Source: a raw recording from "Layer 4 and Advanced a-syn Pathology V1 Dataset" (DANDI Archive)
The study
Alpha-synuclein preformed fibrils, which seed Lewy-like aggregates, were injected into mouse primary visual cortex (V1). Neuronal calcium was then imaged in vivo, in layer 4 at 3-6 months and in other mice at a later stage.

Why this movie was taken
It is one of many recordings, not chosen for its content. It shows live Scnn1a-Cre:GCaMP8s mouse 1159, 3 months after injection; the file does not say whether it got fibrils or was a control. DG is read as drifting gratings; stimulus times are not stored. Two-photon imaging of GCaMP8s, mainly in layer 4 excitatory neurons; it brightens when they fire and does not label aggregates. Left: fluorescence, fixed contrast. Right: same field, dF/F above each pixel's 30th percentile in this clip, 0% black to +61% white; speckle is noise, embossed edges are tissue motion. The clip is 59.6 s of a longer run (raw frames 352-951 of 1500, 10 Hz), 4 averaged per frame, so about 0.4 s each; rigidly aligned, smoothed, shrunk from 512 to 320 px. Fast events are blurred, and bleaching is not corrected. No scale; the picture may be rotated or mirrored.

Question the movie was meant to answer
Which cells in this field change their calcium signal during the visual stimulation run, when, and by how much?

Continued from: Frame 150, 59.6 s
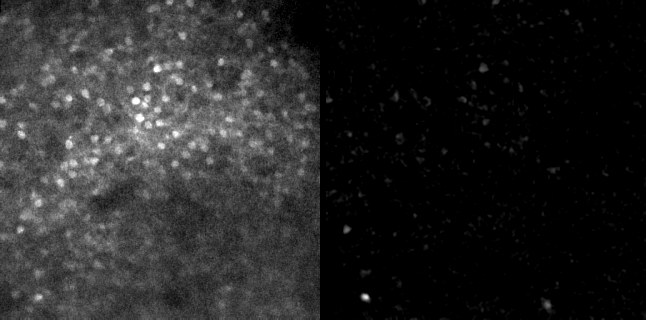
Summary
Layer 4 excitatory neurons of V1 receive thalamic and recurrent input; their spikes admit calcium, which GCaMP8s reports as a fast rise and slower fall. Over the minute, this population alternated between near-silence and sparse firing, and the active cells kept changing. An initially active group dispersed by 2.8 s. Neuropil then rose in short pulses, the larger ones near 6.0, 12.0, 13.6, 16.8-19.6, 26.0, 28.0, 33.6, 38.0, 40.0, 44.0 and 53.4 s, by roughly 10-30%, usually with only a few strongly responding somata. Most bright somata gained no more than the neuropil around them, so they appeared as dark spots: silent cells under shared dendritic and axonal calcium, not displaced tissue. The rises at 13.6 s (one flank) and 28.0 s (upper band) were the most regional and look most like synaptic drive; jGCaMP8s is known for strong, rapid neuropil signals (PMC10060165). Firing was clearest in compact somata: touching the vessel-like patch (13.6 and 26.0 s), in a mid-band trio (18.0-19.2 s), on the vessel side of the band (22.4, 28.4 and 37.6 s), in the upper band (28.0 and 38.4 s) and outside the band (32.4-40 s, 47.6-50 s, 56.8-59.6 s).

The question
Partly answered. The movie identifies which cells change and when, but does not tie them to gratings. Roughly a fifth of about 216 detectable somata rose more than 25% above their surroundings at least once. One upper-band soma jumps by about 70% beyond its surroundings at 28.0 s. A mid-band soma reaches at least +61% at 22.4-22.8, 28.4 and 37.6 s, and an upper-band neighbour fires near 18.6, 28.6 and 38.4 s. A field-edge soma turns on at 32.4 s, peaks near +75% at 37.2-38.0 s and declines by 40 s. The patch-touching soma responds at 12.0 s, peaks at 14.0 s and is nearly gone by 16.0 s; a different soma near that patch fired at 0.4-2.0 s. The ratio display saturates at +61% and the brightest somata also saturate the fluorescence view, so large amplitudes are approximate or lower bounds. Shared pulses recur irregularly, with at most weak periodicity. Without stimulus times, orientation tuning and evoked responses cannot be assessed, nor can any fibril effect.

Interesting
1. Cells outside the dense band often fire on their own schedule. The distant soma is the same cell at 0-7 s, 47.6-50 s and 56.8-59.6 s. Different receptive fields, tuning or laminar position could explain this. Confidence: moderate to high for independent firing, low for cause. Test: receptive-field mapping, tuning curves and depth reconstruction.

2. Broad neuropil pulses recur, as they also do in another run of this mouse and a run of a different one. They grow with labelling and leave soma contrast intact, which argues against focus shift, stray light or gain change as the main cause. In layer 2/3 of other mice, neuropil responds reliably to gratings and is coherent over at least 200 micrometres (PMC5519560). Arousal, running or gratings could drive them. Confidence: high for recurrence, moderate for neural origin, low for source. Test: stimulus log, pupil and treadmill recordings, plus a calcium-independent red reference channel.

3. Of the ten brightest resting somata, about half never rise more than about 20% above their surroundings, while others are among the strong responders. Brightness therefore does not predict activity. The quiet ones may express more indicator, be poorly driven, or have raised resting calcium; sustained firing would also raise the baseline used here. Confidence: moderate. Test: repeated grating trials, ratiometric calcium imaging, and post hoc expression and phospho-synuclein staining matched to the same cells.

